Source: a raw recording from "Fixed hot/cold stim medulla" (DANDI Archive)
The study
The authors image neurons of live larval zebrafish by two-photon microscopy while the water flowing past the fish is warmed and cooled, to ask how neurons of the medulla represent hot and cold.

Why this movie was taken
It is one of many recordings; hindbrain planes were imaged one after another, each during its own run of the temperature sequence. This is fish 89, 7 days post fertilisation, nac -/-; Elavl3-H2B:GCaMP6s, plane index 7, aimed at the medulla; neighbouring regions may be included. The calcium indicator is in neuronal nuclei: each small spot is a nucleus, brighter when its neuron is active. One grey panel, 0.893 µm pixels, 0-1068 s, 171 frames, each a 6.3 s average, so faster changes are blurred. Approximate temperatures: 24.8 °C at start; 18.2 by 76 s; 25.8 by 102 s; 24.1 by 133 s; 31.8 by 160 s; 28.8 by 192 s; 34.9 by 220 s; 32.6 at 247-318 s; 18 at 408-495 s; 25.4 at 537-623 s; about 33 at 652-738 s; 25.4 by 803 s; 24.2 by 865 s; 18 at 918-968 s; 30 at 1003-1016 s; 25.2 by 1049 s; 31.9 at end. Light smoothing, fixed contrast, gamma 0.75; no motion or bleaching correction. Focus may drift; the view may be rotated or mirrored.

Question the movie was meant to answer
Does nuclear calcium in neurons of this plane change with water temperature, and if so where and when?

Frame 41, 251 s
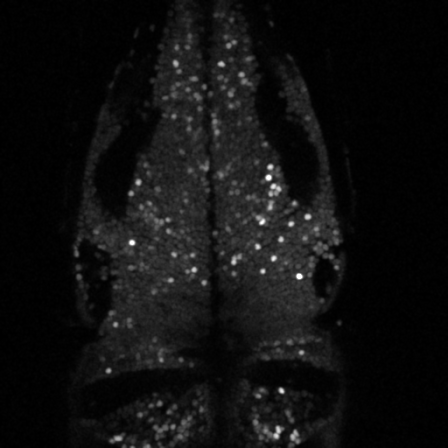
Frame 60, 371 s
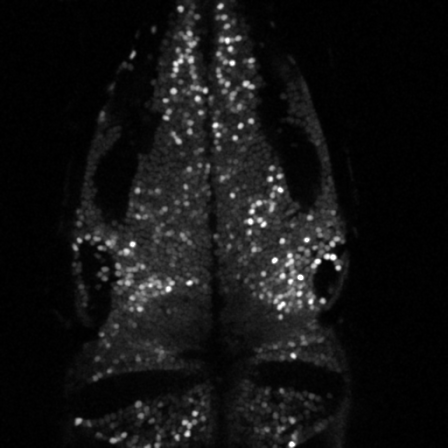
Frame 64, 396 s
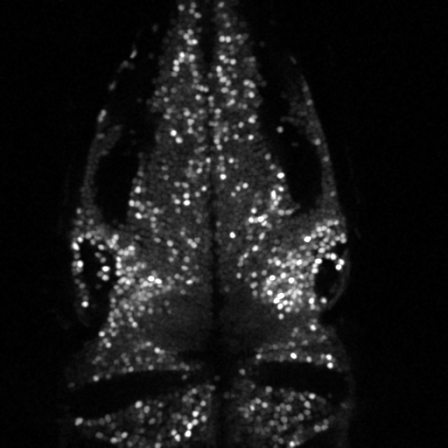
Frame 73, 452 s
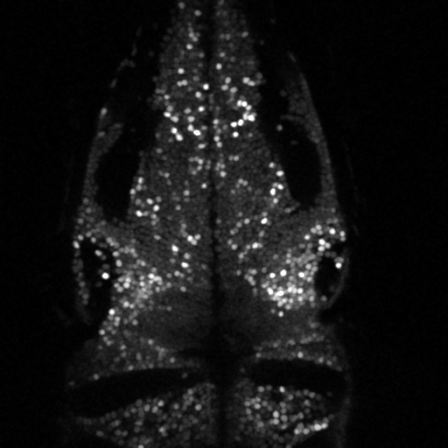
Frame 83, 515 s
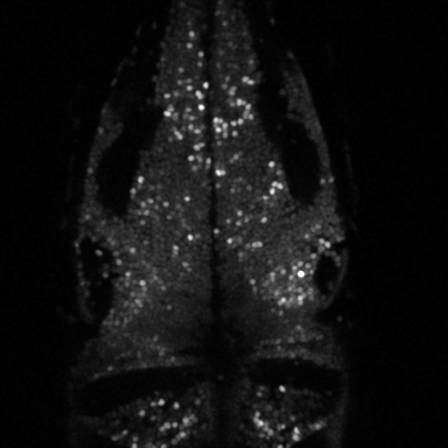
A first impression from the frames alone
Neurons nearest the spinal cord fire as water falls from warmth, ahead of the rostrolateral cold groups. Seen: these neurons are bright at 333-371 s and 760-792 s, while the water is still warm and falling and before or as the rostrolateral groups build; they weaken as the fall slows (829 s). They also brighten somewhat at 239-251 s, just after the drop from 34.9 to about 32.6 °C, which the notes read as a handover to motor circuits. Inference: a 'warm-off' population, perhaps signalling relief from heat or easing heat-driven motor suppression. Its position suggests premotor or spinally projecting neurons, or a spinal/dorsal-root thermal route separate from a trigeminal one.

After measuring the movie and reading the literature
Hindbrain neurons that fire when lasting warmth fades
In larval zebrafish, some hindbrain neurons, in one fish most densely near the spinal cord, become active while water cools after a long warm spell but mostly ignore an equally fast cooling from room temperature later in the run.

Two limits come first. No movie randomises how long or how hot the warm spell was, and none records the tail or traces axons, so cause and cell identity cannot be settled here. And in the main movie 13 of the 19 caudal cells also burst at about 75 s, at the end of a cooling from baseline, which goes against a purely warm-dependent response.

The observation itself holds. After aligning the sliding tissue, the unselected caudal tip brightens from 0.092 at 314 s to 0.165 at 332 s, while the rostrolateral cold region goes only from 0.131 to 0.140. The second fall from warmth repeats the rise, and it fades by 829 s as the fall slows. Both sides take part.

To avoid circular selection, I chose caudal nuclei on the first warm fall alone. In three planes of this fish, 50 of 76 responded again in the second warm fall. Only 6 of 76 responded when water later fell from 24 to 18 °C at a similar rate, and none when it fell from 30 to 25 °C after only about 40 s above 25 °C. So neither cooling rate nor being warm now is enough. A model with sustained-warmth history fits left-out movies best (mean R² 0.64), but it was built after looking and serves only as a description.

Repetition is partial. Fish 94 gives 6 of 9 on the same test, though its cells are not concentrated caudally and its unselected caudal mean does not rise in the first warm fall. Fish 62, warmed only to 31 °C, and a deep plane of this fish are negative. Caudal concentration is therefore shown in one fish: 19 of 61 nuclei against 19 of 536 elsewhere. In plane 4 bright cells form bilateral lateral crescents.

Could processing produce it? The 6.3 s averaging and fixed contrast blur fast events but cannot create opposite outcomes for similar ramps. Absent motion correction is the real hazard: shift correlates with activity. But equal shifts accompany strong activity in warm falls and little in others. One plane cannot exclude all axial focus change, and averaging could hide brief motor bursts.

Relief from heat, easing of motor suppression, premotor or spinal projection and a dorsal-root route remain untested. No source paper was found, only the record. The nearest paper that I opened, on mouse cortex (PMC9946826), already shows cooling coded relative to an adapted temperature; what is left as new is the dependence on a preceding warm spell in the larval medulla. A decisive test is identical downward ramps after 10, 40 and 120 s of warmth, from several peaks, in random order, with tail recording and spinal backfill.

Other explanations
1. Tissue shift or focus drift locked to temperature. The image slides with temperature (-2.8 to +6.1 px) and shift correlates with caudal activity (r -0.53 to -0.60), which speaks for it. Against: residual caudal shift after registration is at most 0.6 px; in plane 4 a -2.0 px shift goes with activity 0.67 (775-803 s) and 0.12 (895-918 s), and in plane 3 -1.8 and -1.4 px go with 0.88 and 0.01. Single nuclei light up among unchanged dim neighbours. Axial focus itself was not measured. About 5%.

2. Plain cooling-rate neurons. Against: held-out 50/76 against 6/76 at similar rates. For: the 75 s burst. About 5% as a full account.

3. Tuning to a 22-30 °C band. Against: silent while warming through it (0.01-0.05 in fish 89) and at the 25 °C plateau. About 2%.

4. Motor or arousal state tied to cooling from heat. No tail recording. Brief bursts at 75 s, about 540 s (main) and 980-1000 s show that some cells can join sudden events (2/19, 2/17, 2/12 caudal cells exceed half range in the later windows). Smooth ramps in three separate runs favour a thermal drive but do not exclude a tonic state. About 25%.

5. Order or habituation: the weak falls from baseline at 865-918 s come late. The first fall is also weak before its end (7 of 76 cells), but the 75 s burst in the main movie leaves this partly open. About 10%.

These overlap with the best explanation and need not sum to one.

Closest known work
PMC9946826 (opened with find terms), mouse cortex: the nearest paper that I opened. Same: cooling responses defined relative to an adapted temperature. Differs: cortex, 2 s stimuli, and cooling was effective at every adapting temperature tested, whereas here cooling from about 24 °C is mostly ineffective. Left as new against it: dependence on a preceding warm spell, in larval zebrafish medulla.

PMC8374708 (not opened; abstract opening only): lamina I projection neurons; a loose relative.

From memory only, untested: a 2018 study by Haesemeyer and colleagues of heat-evoked swimming in larval zebrafish, which I recall describing heat ON and OFF hindbrain cells. An id tried from memory is not in the open collection. If the recall is right, warm-off cells as such are not new.

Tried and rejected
- Shift or drift as the cause: matched shifts with unequal activity, local registration.
- Temperature level, plain cooling rate, cooling rate gated by current warmth: poor cross-movie fits.
- 'Nearest the spinal cord' as a general rule: rejected; 19 of 38 cells in the main movie lie elsewhere and fish 94 shows 6/80 against 32/537.
- Warm-only selectivity outside the caudal zone: weaker. All nuclei in the main movie chosen on the first warm fall: 49/99 repeat, but 23/99 also respond to the third fall, since many are cold cells.
- Held-out test in fish 62: 17/56 repeat against 24/56 in the third fall; in plane 15, 6/32 against 25/32. Both negative.
- Unselected caudal ROIs in general: 11/61 (main) and 17/80 (fish 94) do rise in the 30→25 °C fall, so other caudal cells do respond to it.
- Unselected normalised caudal mean in fish 94 does not rise in the first warm fall.
- Saturation: 0.05% of pixels.

